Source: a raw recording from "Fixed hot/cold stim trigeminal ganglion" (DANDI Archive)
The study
Larval zebrafish were imaged by two-photon microscopy while flowing water was warmed and cooled in a fixed sequence, to ask how trigeminal ganglion neurons (somatosensory neurons of the head) respond to hot and cold. The description also names the lateral hypothalamus.

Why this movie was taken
It is one of several planes (index 4) from fish 81, 6 days old, nac -/-; Elavl3-H2B:GCaMP6s, each plane with its own run; not chosen for its content. The plane is aimed at the trigeminal ganglion; neighbouring brain and ganglia may be in view, and no labels identify structures. Nuclear GCaMP6s brightens as neuronal calcium rises. 'vglut' in the file name may mean a second label. Single panel, 0.434 µm pixels (field about 167 µm), 0-1073 s, 198 frames, each averaging 13 raw frames (5.4 s), so brief events are blurred. Fixed contrast, slight smoothing, no motion or bleaching correction; sideways or depth shifts can mimic activity. Orientation may be rotated or mirrored. Water (°C): 24.5 at 0 s, 18.7 at 79 s, 24.9 at 116 s, 29.9 at 164-177 s, 28.1 at 196 s, 32.9 at 224 s, about 32 to 310 s, 18 at 415-499 s, about 25 at 547-629 s, 31.5 at 662-732 s, 25.3 at 813 s, 24.3 at 868 s, 18 at 924-971 s, 28.2 at 1012 s, 24.9 at 1053 s, 30.1 at 1073 s.

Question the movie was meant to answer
Does nuclear calcium fluorescence change with water temperature, and if so where, when and in which direction?

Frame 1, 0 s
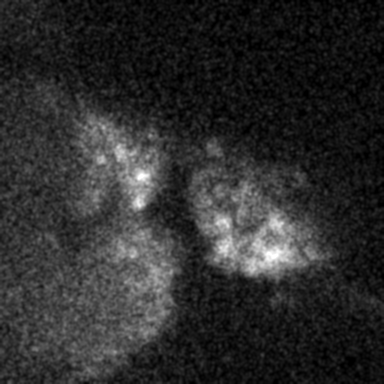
The compact cell cluster, about 60 µm across and set apart from the larger tissue by a dark gap, is probably the trigeminal ganglion. The broad, dimmer mass with a curved margin is probably brain, and the bright patch along its edge could be brain or another ganglion. Trigeminal somatosensory neurons send peripheral axons into the head skin and central axons into the hindbrain. In general, thermosensory endings open temperature-gated channels such as TRP channels, the cell fires, and calcium entering the soma spreads to the nucleus. Nuclear GCaMP6s therefore gives a slow, smoothed readout of firing.

The experiment will warm and cool the water to ask which neurons respond, in which direction, and whether they follow absolute temperature, its rate of change, or both.

At 24.5 °C, before the first cooling, GCaMP6s is already uneven: a few nucleus-sized spots and a dense group along one border of the cluster outshine their neighbours, while the rest of the cluster is dim and grainy. These cells may have higher resting calcium or tonic firing, but more indicator, tighter packing, better focus or a second label would look the same. One frame cannot show a response, so this is the baseline for comparison.

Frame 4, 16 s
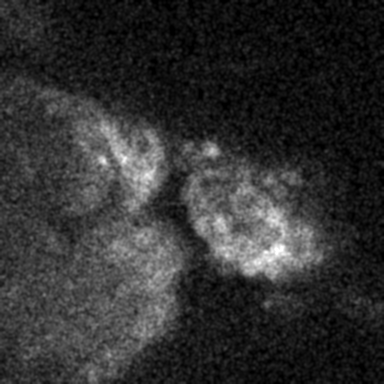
The ganglion and the neighbouring tissue have most likely moved slightly through the focal plane, so this interval gives no clear sign of a thermal response. Over 16 s the cluster's outline and internal pattern change step by step: the bright nuclei along its brain-facing side soften, and a dim core appears within a brighter rim. That core may be a pocket of axons or other space with few labelled nuclei, but this is a guess. At the same time the patch at the brain's edge loses its brightest spots and becomes a rounded lobe, and the brain margin changes shape. Calcium cannot redraw tissue borders.

One neuron on the ganglion's outer edge, near the lobe-facing tip, brightens steadily and stays bright. It could be firing more, perhaps to early cooling, but a fainter neighbour emerges beside it, so both may simply be coming into focus. The 0 s pattern is therefore a poor baseline for individual cells; later responses need comparison with frames at matching depth.

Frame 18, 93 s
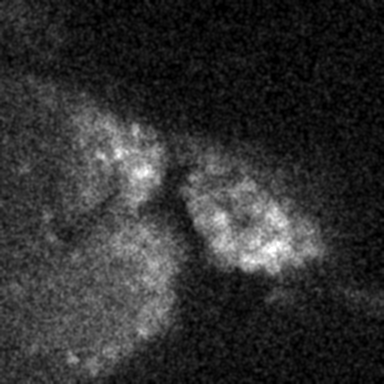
As the water cools to 18.7 °C and begins to rewarm, three trigeminal neurons probably fire, although the ganglion shows no shared response. Two are neighbours on the outer edge near the lobe-facing tip. One is bright by 44-54 s; the other climbs as cooling continues and peaks at about 76 s. Both fall to background by 93 s, soon after the water starts to rewarm. The third, on the brain-facing rim, flares at 49-60 s, early in the ramp, and fades while the water is still cooling, as an adapting cell would. The quiet parts of the ganglion keep the same texture when the pair is lost, which favours calcium clearance over a depth shift. A single ramp cannot exclude spontaneous firing.

In the lobe, a cell at the outer edge brightens to a peak at 76-82 s, around the coldest point, and fades as the water rewarms. Several nuclei in the brain and along its margin are bright from about 71 to 87 s and gone by 93 s; they may be central neurons driven by cold, or firing with a movement. The neuron noted at 16 s is a different cell and had faded by 44 s, before the coldest water.

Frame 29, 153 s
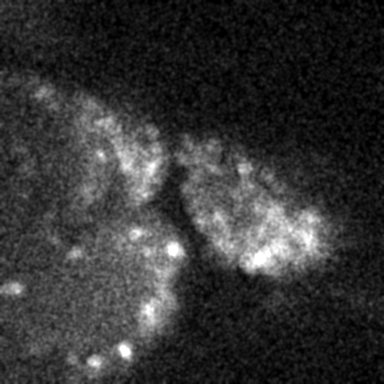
Two ganglion neurons probably respond to a small cooling dip, because the water slips from 24.9 °C at 116 s to 23.6 °C at 134 s before it warms. One sits on the outer edge near the lobe-facing tip, the other on the brain-facing rim. Both begin to rise by 125 s, are bright from about 131 to 142 s and are lost by 147 s, as the water turns upward. They lie within about 1 µm of two neurons that brightened in the first cooling, so they are probably the same cells, sensitive to falling temperature rather than to deep cold. From 93 to 120 s the ganglion had been nearly steady.

At 153 s, in rapidly warming water at about 27 °C, many neurons fire together. Within one frame about thirty spots brighten, in the brain, along its margin, in the lobe and in a group at the ganglion's far end, while only the fading rim neuron dims. A depth shift should remove nuclei as well as add them, so a synchronous burst explains this better. The tissue also jumps sideways by under 1 µm, so a movement of the fish, possibly warming-evoked, may have driven the burst or accompanied it.

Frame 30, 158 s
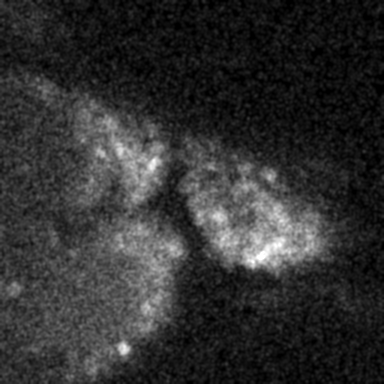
The burst seen at 153 s is dying away, and the calcium in each nucleus clears at its own pace. Most of the brain nuclei fall to a small fraction of their brightness within one frame, about 5 s, yet a nucleus at the brain's margin keeps about two-thirds and another, next to the ganglion, a little under half. The ganglion's far-end group falls to about a third or less, so that end looks narrower and the dim core within a brighter rim stands out again. Unequal decay in tissue of little-changed texture suits firing that has stopped better than a shift of depth, although the tissue also slides back slightly. The speed is plausible, since nuclear GCaMP6s signals in larval zebrafish have been modelled with a decay time near 2 s (PMC7694941).

The water is still warming towards 30 °C, so heat could have set the burst off, but its brevity argues against cells that report warmth steadily. A nucleus on the ganglion's side away from the brain and another inside the brain-facing rim now stand out more; warming could be driving them, but a change of depth would look the same.

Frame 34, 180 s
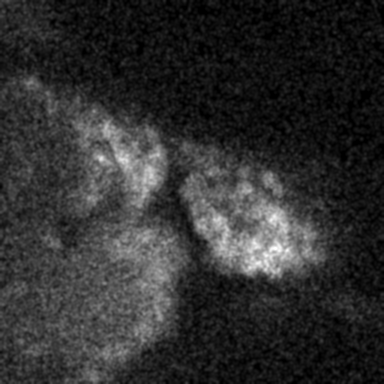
The ganglion shows no clear shared calcium rise while the water is held near 30 °C, so sustained, population-wide heat firing is not apparent at this depth. The last bright nucleus at the brain margin vanishes between 158 and 163 s, and the compact bright streak along the ganglion's edge breaks up in the same step. Both had brightened at 153 s, so this is most simply the end of that brief burst, as nuclear calcium clears while warming slows; the burst cells do not keep firing in the steady warmth.

The two ganglion nuclei noted at 158 s do not hold a steady response. The one on the side away from the brain fades, is lost at 169 s and returns by 174 s, while the one in the brain-facing rim dims at 163 s and recovers at 169 s. Separate bursts of firing remain possible, but small depth shifts probably explain much of this, weakening the case that warming was driving them.

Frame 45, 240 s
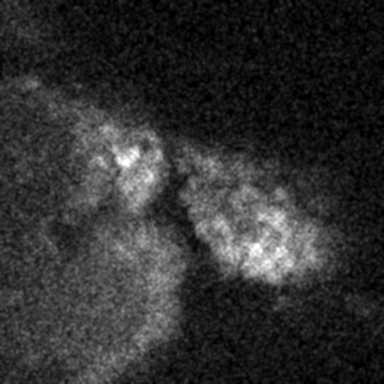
One trigeminal neuron now gives the most convincing heat-related response so far, probably firing as the water rewarms from 28.1 to 32.9 °C. Its nucleus, in the ganglion's bright part farther from the brain lobe, jumps at 202 s, stays near its brightest to 234 s and is only somewhat dimmer at 240 s. The surrounding pattern and outline hold fairly steady during the rise, so calcium entry explains it better than movement. The early onset, near 29 °C, and no clear flare at the earlier 30 °C hold, hint at sensitivity to warming rate rather than a fixed threshold, but one event could be spontaneous.

At 212 s, at about 31 °C, the ganglion's far end and several brain-margin nuclei brighten together and then fade, a weaker version of the burst at 153 s, with almost nothing dimming. Rapid warming accompanies both, so heat or a heat-evoked movement may trigger this synchronous firing.

In the lobe, a small group of nuclei brightens by 218 s and remains bright at 240 s, possibly a more sustained heat response, though the tissue is also sliding. Otherwise most ganglion cells show no matching rise, so any thermal response is sparse.

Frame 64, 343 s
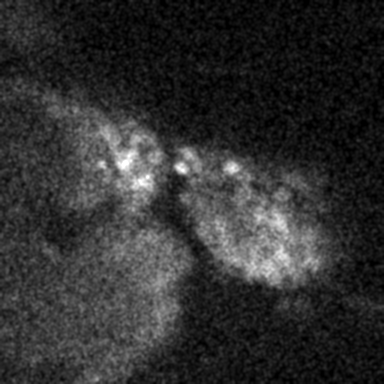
Two trigeminal neurons probably fire as the water cools from 32 °C. Their nuclei, one at the ganglion's tip facing the brain lobe and one along its outer edge, are indistinct at 327 s but outshine the cluster at 343 s, while the ganglion's overall outline holds. The outer-edge cell lies within 1 µm of one that brightened in the first cooling, so it is probably the same neuron responding again. It began near 23 °C then and near 30 °C now, which points to falling temperature rather than absolute cold. Fainter ring-like nuclei also emerge nearby, so a small focus shift could contribute.

The earlier heat neuron stays prominent to about 245-251 s and then fades while the water is near 32 °C, as an adapting cell would. During the hold another outer-edge neuron is bright at about 245-290 s, beginning as the water eases from 32.9 to 31.9 °C. It sits where a cell fired in both earlier coolings, so even this slight fall may have driven it. A nucleus farther from the tip brightens at 294-316 s with no clear thermal cause, and the far end flashes briefly at 272 s.

The lobe's bright group persists into cooling, and one part brightens further.

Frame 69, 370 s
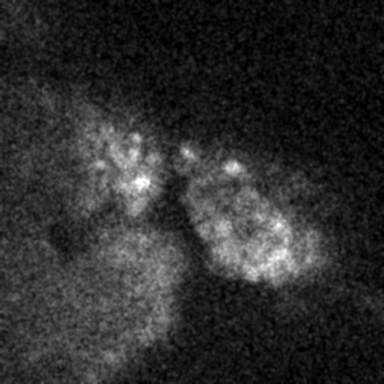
The two cooling candidates now part ways. The trigeminal neuron on the ganglion's outer edge keeps high nuclear calcium as the water continues cooling towards 18 °C: its nucleus is brightest around 354-359 s and still stands out at 370 s. Sustained firing during cooling would explain this, although slow clearance of nuclear calcium prolongs the signal. The neuron at the tip dims sharply by 349 s and is almost lost by 365-370 s, which fits a brief, adapting burst near cooling onset. As it fades, its immediate neighbour becomes more distinct and outlasts it, suggesting either staggered firing or a change of depth.

Depth is a real concern: from about 359 s the ganglion gradually shows a dim core within a brighter rim and its outer flank fades, while the brain's dark cleft reappears. The outer-edge nucleus persists through this drift, so it remains the stronger candidate. In the brain-edge lobe, one spot intensifies by 365 s while another fades, so no shared cold response is evident there.

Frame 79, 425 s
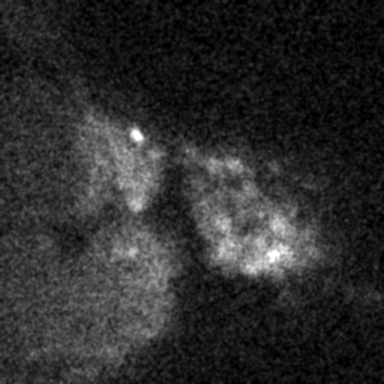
As the water cools to 18 °C, one cell at the outer edge of the brain-edge lobe gives the clearest sustained cold-related signal so far, probably through continued firing. Its nucleus, already faintly visible at 370 s, brightens in place from about 376 to 398 s and still dominates at 425 s. A nucleus in the same place peaked at 76-82 s, around the first cold minimum, so this is probably the same cell responding again. The lobe's identity is unknown, so the cell could be sensory or a central neuron receiving cold input.

Other bright spots in the lobe fade meanwhile. One had been bright since about 218 s in the hot water and declines to its former level by about 400-415 s, which fits loss of heat drive, although focus could contribute.

In the ganglion, a neuron in the bright end farthest from the lobe also stands out from 398 s and stays bright, perhaps cold-driven. The outer-edge candidate dims unevenly, already while the water is still cooling, until by 425 s it barely exceeds its neighbour, which fits adaptation. Slow changes in the ganglion's texture mean depth drift may contribute to both. Rewarming will show whether the lobe cell tracks absolute cold.

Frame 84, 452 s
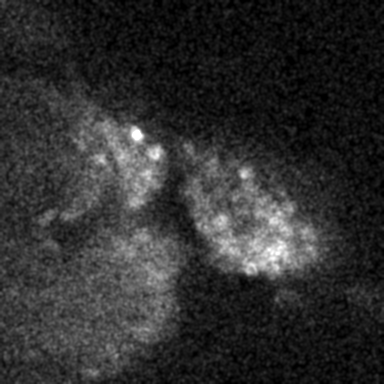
With the water held at 18 °C, the cell at the outer edge of the brain-edge lobe keeps its nuclear calcium high. Its nucleus stays bright and in place through 452 s, as expected if it keeps firing in steady cold rather than only while temperature falls. A high resting signal would look the same, so rewarming remains the test. A neighbouring lobe cell, on the side facing the ganglion, brightens stepwise from about 436 s and is distinct by 441-452 s, possibly a delayed cold response.

In the ganglion, two nuclei near the lobe-facing end fade after 436 s, and another slightly deeper along the outer edge stands out by 452 s. Staggered firing is possible, but a slow depth change probably contributes: ring-like nuclei sharpen at the far border, and a beaded strand appears beside the brain's cleft and persists. The far-end candidate stays bright until 447 s, then merges with its neighbours, weakening the case for a sustained cold response. No ganglion-wide response appears.

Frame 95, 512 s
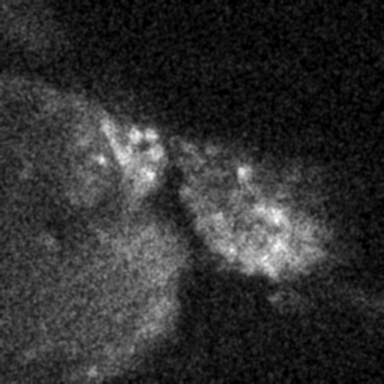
The lobe cell keeps its nuclear calcium high through nearly the whole hold at 18 °C, as expected if it keeps firing in steady cold. It stays near its peak to 485 s, loses only a little brightness at 490-507 s, perhaps by slow adaptation or slight drift, and is dimmer again at 512 s as the water starts to rewarm.

Its ganglion-facing neighbour builds later, is brightest from about 458 to 490 s and dims clearly by 512 s. In the ganglion, the outer-edge nucleus noted at 452 s behaves similarly: it is brighter from 463 to 490 s and weaker by 501-512 s, though still distinct. It lies about 7 µm from the outer-edge neuron that fired during the cooling ramp, so the two are separate cells: one answers falling temperature and fades, the other is recruited once the cold has settled. Both late cells could be delayed cold responses.

Depth drift may contribute: a third lobe nucleus emerges by 479 s and persists, the lobe's brain-facing border sharpens into a streak, and the beaded strand beside the brain's cleft is lost. No ganglion-wide cold or rewarming response appears.

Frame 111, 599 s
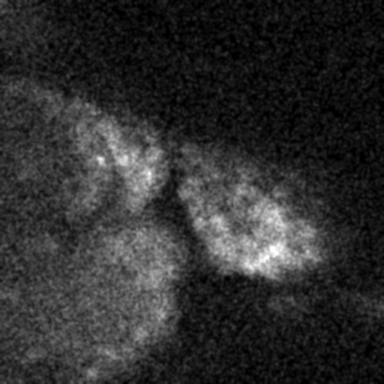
The ganglion neuron on the outer edge now behaves most like a delayed cold-responsive cell, falling quiet as rewarming proceeds. Its nucleus is still bright at 523-528 s, near 22 °C, then declines over several frames to background by about 545 s, and does not return through 599 s, when the water has held near 25 °C. The gradual loss fits an end of cold drive followed by calcium clearance better than a sudden depth shift, although slow drift continues.

The lobe's cold cell declines just as smoothly, from 512 s to background by about 539 s, while the water climbs from 19 to 24 °C. Together with its high signal through the hold, this supports firing that depends on cold. Its neighbour, by contrast, stays bright to 556 s and is gone by 572 s; lingering until about 25 °C argues against simple tracking of absolute cold in that cell.

Another ganglion cell, farther along the outer edge, stands out at 556 s and is gone by 572 s, perhaps a brief burst. From 572 s the dim core and brighter rim return and the outer flank fades, again suggesting drift. No shared rewarming response appears.

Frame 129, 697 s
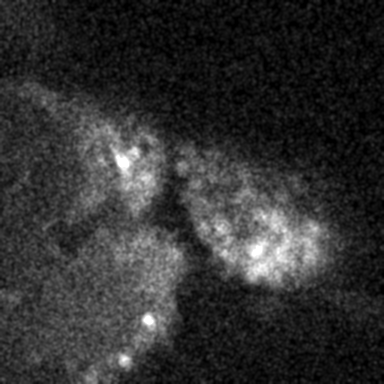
A trigeminal neuron probably fires early in the hold near 31.5 °C, making it a strong heat candidate. Its nucleus, in the ganglion's bright end farther from the lobe, rises from about 664 s, is prominent by 675 s and remains so at 697 s. The dim core and outline hold through its onset, favouring calcium entry over movement. It lies within 1 µm of the neuron that responded from 202 s, so the same cell probably answered both strong warmings. Its rise comes as the temperature levels off; a warm threshold could explain this, but so could a rate response delayed by skin warming and slow nuclear calcium.

Through most of the warming, the other ganglion cells show no shared rise. At 697 s, however, the ganglion's far end, two nuclei at the brain margin and several lobe nuclei brighten together while no nucleus is lost. The pattern resembles that of 153 s, so this is probably another brief synchronous burst. The tissue slides by nearly 1 µm in the same step, so a movement of the fish may have accompanied it. One of the lobe nuclei sits where a cell stayed bright through the previous hot period, and may be heat-driven.

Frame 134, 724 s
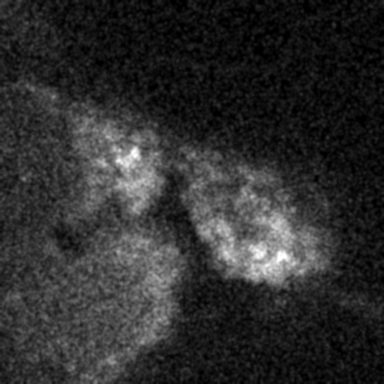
The trigeminal heat candidate loses its calcium signal while the water is still near 31.5 °C, so its response is probably transient and adapting rather than a steady report of warmth. Its nucleus remains the brightest in the ganglion at 703 s, is weaker at 708 s and blends into its neighbours by 714-719 s. The episode of about 35-40 s resembles that at 202-245 s in the same place, as a repeated phasic heat response would. A neighbour toward the far end stands out at 714 s, fades, then returns at 724 s, too unsteady to call a response.

The burst of 697 s ends: one brain-margin nucleus falls to about half by 703 s, the other almost completely, and both are gone by 708 s, while the ganglion's far-end group fades with them. The brightest lobe nucleus also drops to its neighbours' level. These unequal declines fit calcium clearance after brief firing.

One lobe nucleus behaves differently: it brightened at 697 s and is still high at 724 s. It sits where a lobe cell was bright from about 218 s in the previous hot water, so sustained heat drive is plausible, but the tissue also lies in a similar shifted position both times, and focus could have revealed it.

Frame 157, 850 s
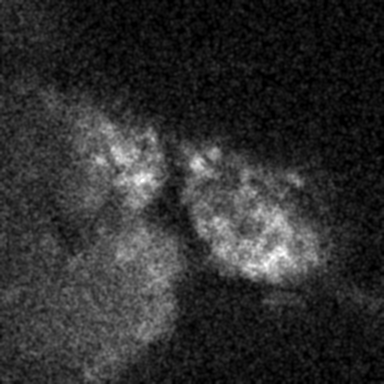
Cooling from 31.5 °C towards 25 °C probably drives a small group of trigeminal neurons at the ganglion's lobe-facing tip. Their nuclei are barely distinct at 724 s, emerge by 746 s and brighten by 784 s. One dominates at 806 s, weakens at 828 s and is bright again at 850 s beside a neighbour, when the water has nearly levelled off. One of the group lies within about 1 µm of the tip neuron that brightened at 343 s in the earlier cooling from 32 °C, so repeated sensitivity to falling, still mild temperatures is plausible. The brain's dark cleft narrows as the group appears, so a depth shift may have helped reveal it.

The outer-edge neuron that fired in both earlier large coolings, starting near 23 °C and near 30 °C, brightens again at 801-817 s, at about 26 °C and falling, and fades as the temperature levels off. Its response on three downward ramps from different temperatures favours detection of cooling over absolute cold.

A nucleus farther along the edge appears faintly at 828 s and more clearly at 850 s. In the lobe, the nucleus bright since 697 s declines gradually as the water cools, reaching its earlier level by about 850 s, while a different cell flares at 828 s. No ganglion-wide cooling response appears.

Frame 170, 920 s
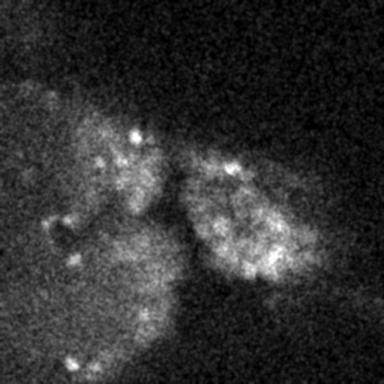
One trigeminal neuron probably fires as the water cools from about 24 °C towards 18 °C, giving the ganglion's clearest repeated cooling response. Its nucleus, on the outer edge just behind the lobe-facing tip, is faint at 882 s, distinct by 893-899 s and dominant at 910 s. The ganglion's outline holds, favouring calcium entry over movement. It lies within about 1 µm of the nucleus that brightened at 54-82, 343-370 and 801-817 s, so probably the same neuron has answered all four large coolings, beginning at several different temperatures.

In the tip group, one nucleus weakens while its neighbour peaks at 871 s, near steady 24 °C, and both are dim by 899 s. The neighbour matches the outer-edge cell bright at 16-33 s, also near 24 °C in slowly cooling water, so it may prefer slow, mild cooling.

From 915 to 920 s several brain nuclei brighten, near 19 °C. The ganglion's texture does not change, so firing is likelier than a depth shift. Several coincide with brain nuclei lit at 71-87 s near the first cold minimum, so cold input or cold-evoked movement is plausible. The lobe's outer-edge cell, in place with the earlier cold-responsive one, also brightens sharply.

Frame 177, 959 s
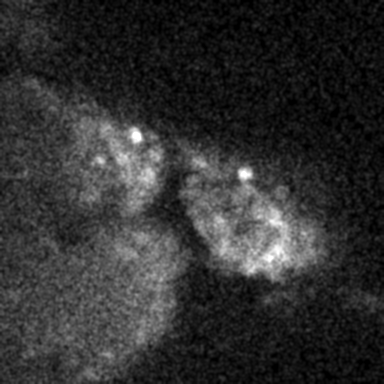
Steady cold probably sustains firing in the cell at the lobe's outer edge: its nucleus stays bright and in place from 920 to 959 s, with the water near 18 °C. It lies within 1 µm of the nucleus that was bright around the first cold minimum and through the previous cold hold, so one cell has probably responded in all three cold periods.

In the ganglion, the cooling candidate dims by 931-937 s, as the temperature levels off. Several brain nuclei are still visible then, so this fits a phasic response to falling temperature, followed by calcium clearance, better than a depth shift. A separate nucleus about 7 µm farther along the outer edge emerges by 948 s and is brilliant by 959 s. It sits where a nucleus brightened late in the previous cold hold, so a delayed cold response in the same neuron is now more likely than a chance burst.

The brain nuclei fade from 937 to 948 s while the ganglion's texture stays unchanged, so they have probably stopped firing as the cold becomes steady. No ganglion-wide cold response appears.

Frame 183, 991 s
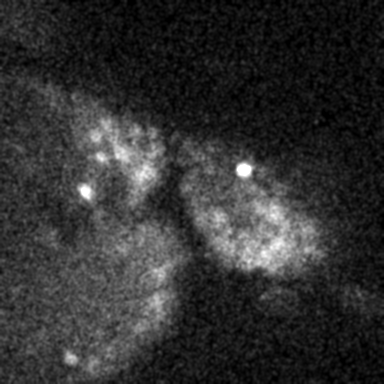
The lobe's outer-edge cell probably loses its cold drive as the water starts to rewarm. Its nucleus stays bright to 970 s, at the end of the 18 °C hold, declines slightly over 975-986 s and drops steeply at 991 s, at roughly 22-23 °C. Its signal also fell during the previous rewarming, supporting cold-sustained firing, although a neighbour emerges beside it from 970 s.

The ganglion's outer-edge neuron does the opposite: it stays bright through the hold, then its nucleus looks brighter and larger by 986-991 s. Continued calcium entry during rewarming would explain this and argues against simple tracking of absolute cold; rewarming-evoked or spontaneous firing, or better focus, remain possible. No ganglion-wide rewarming response appears.

At 991 s, during the fast rewarming, a brilliant nucleus appears on the lobe's brain-facing side, with others in the lobe and near the brain margin. Apart from the lobe cell that was already fading, no nucleus is lost, and the ganglion's texture does not change. Brief firing is therefore more likely than a depth shift, driven perhaps by the rapid warming or by a movement.

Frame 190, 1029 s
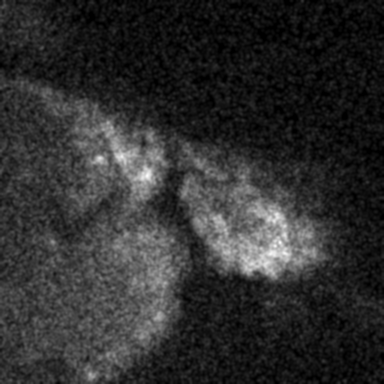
The ganglion's outer-edge neuron loses its calcium signal as rewarming proceeds, so the calcium entry suggested at 991 s did not last. Its nucleus is still bright at 1002 s, is clearly weaker at 1008 s and is gone by 1013 s, with the water at about 28 °C. A nucleus in the same place outlasted the previous cold hold and declined during rewarming at 528-545 s, so a delayed, cold-linked response in one neuron is plausible. The decline over two frames is compatible with clearance once firing stops, since a decay time near 2 s has been used for nuclear GCaMP6s in zebrafish (PMC7694941), though the tissue is also sliding.

The nuclei beside the lobe and at the brain margin that lit at 991 s fade by 1002 s, as a brief burst would. Two nuclei emerge at the ganglion's tip at 1002 s and are gone by 1013 s. One cell in the lobe's ganglion-facing part flares at 997-1002 s and falls to about its neighbours' level by 1013 s, perhaps a brief warming-evoked burst, though movement could also explain it.

From 1013 to 1029 s the view is steadier, with the dim core and brighter rim returning. No shared ganglion response follows the 28 °C peak or the early cooling.

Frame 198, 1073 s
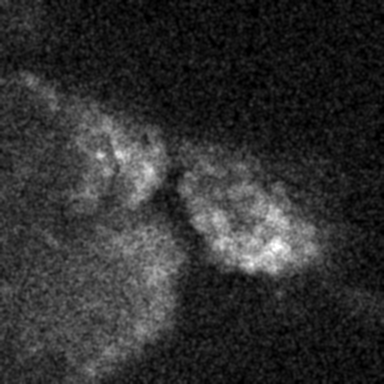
A trigeminal neuron just behind the lobe-facing tip probably fires as the water cools from about 28 °C to 25 °C. Its nucleus is faint at 1046 s, distinct by 1051 s and bright at 1057 s, while the ganglion's outline and its lobe-facing neighbours change little, favouring calcium entry over movement. By 1068 s, with rewarming under way, it is lost. It lies within 1 µm of the cell bright at 44-85 s and 131-142 s, when the water was also cooling, but about 8 µm from the neuron of 910 s, which hardly responds now. Different cooling cells therefore seem tuned to different falls, perhaps in their size or duration.

A cluster toward the ganglion's far end brightens from 1035 to 1051 s and stays bright through rewarming to 30 °C, so it does not follow temperature in one direction; focus could contribute. In the lobe, one nucleus fades by 1046 s. The earlier heat neuron does not clearly flare at 28-30 °C.

No shared ganglion response appears in this final swing. Across the movie, thermal responses are sparse and mostly transient, with cooling-linked ones recurring in the same few cells near the tip and outer edge. Drift still limits certainty about any one of them.

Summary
Trigeminal sensory neurons carry temperature information from the head skin to the hindbrain. In this movie, any firing is read as a nuclear GCaMP6s rise. Mean ganglion brightness did not follow temperature; thermal responses were sparse, but several recurred in the same place, within about 1 µm. One outer-edge neuron fired on all four large coolings (about 44-82, 338-425, 801-817 and 893-931 s), starting anywhere from 30 to about 22 °C and fading as each fall slowed or continued. A neighbour 8 µm away brightened at 44-85 s and in the smaller falls at 131-142 and 1051-1057 s, and a rim neuron at 49-60 and 125-142 s. A third outer-edge neuron was recruited late in both 18 °C holds and faded on rewarming. One neuron responded to both strong warmings (202-245 and 670-708 s). In the lobe, one cell was bright in all three cold periods. Separately, a far-end group of ganglion neurons flashed together with brain nuclei at 153 and 697 s, more weakly at 212 s.

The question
Yes, probably, in a few neurons, and upward. The best cooling evidence is the outer-edge cell: frames with the most similar surrounding texture lack it, and its start does not depend on absolute temperature. The best steady-cold evidence is the lobe cell, which stays high at 381-507 and 920-986 s and falls on both rewarmings. The best heat evidence is the neuron in the ganglion's bright end, but with only two strong warmings; it did not clearly flare at the 30 °C peaks, or at 28 °C late on. A lobe nucleus bright in both hot periods is less secure, because the tissue lay in a similar shifted position both times. No temperature-driven dimming below baseline can be established. The whole field slid over a range of about 4.6 µm, lagging temperature by roughly 50 s; a neighbouring plane of the same fish followed a similar course, and another fish also slid with temperature. Temperature-linked drift of the preparation is therefore real, and focus remains the main limit.

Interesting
1. Cooling appears to be split between cells: one responds on long ramps, one also in small falls, one only after the cold has settled. This could separate rate of change from absolute cold. Confidence is moderate for the repeats, lower for the tuning. Ramps of different rate, size and starting temperature, with a calcium-insensitive nuclear reference, would test it.

2. The lobe cell bright in all three cold periods could belong to another sensory ganglion or be a brain neuron receiving cold input. I am moderately confident that it is one cell. Volumetric imaging with a ganglion marker would identify it.

3. At 153 and 697 s many nuclei brighten at once and almost none are lost, while quiet tissue keeps its texture, so these are probably synchronous bursts rather than changes of depth. Smaller one-sided events occur in the brain and lobe at 920 and 991 s. In a neighbouring plane of the same fish, a far-end group flashed in warming, hot and cooling water, so heat alone is probably not the trigger. The tissue jumped by under 1 µm at 153 and 697 s, so movement, perhaps with touch to the head skin, may drive them. Confidence is moderate for firing, low for cause. Tail or jaw tracking and paralysed fish would distinguish heat from movement.

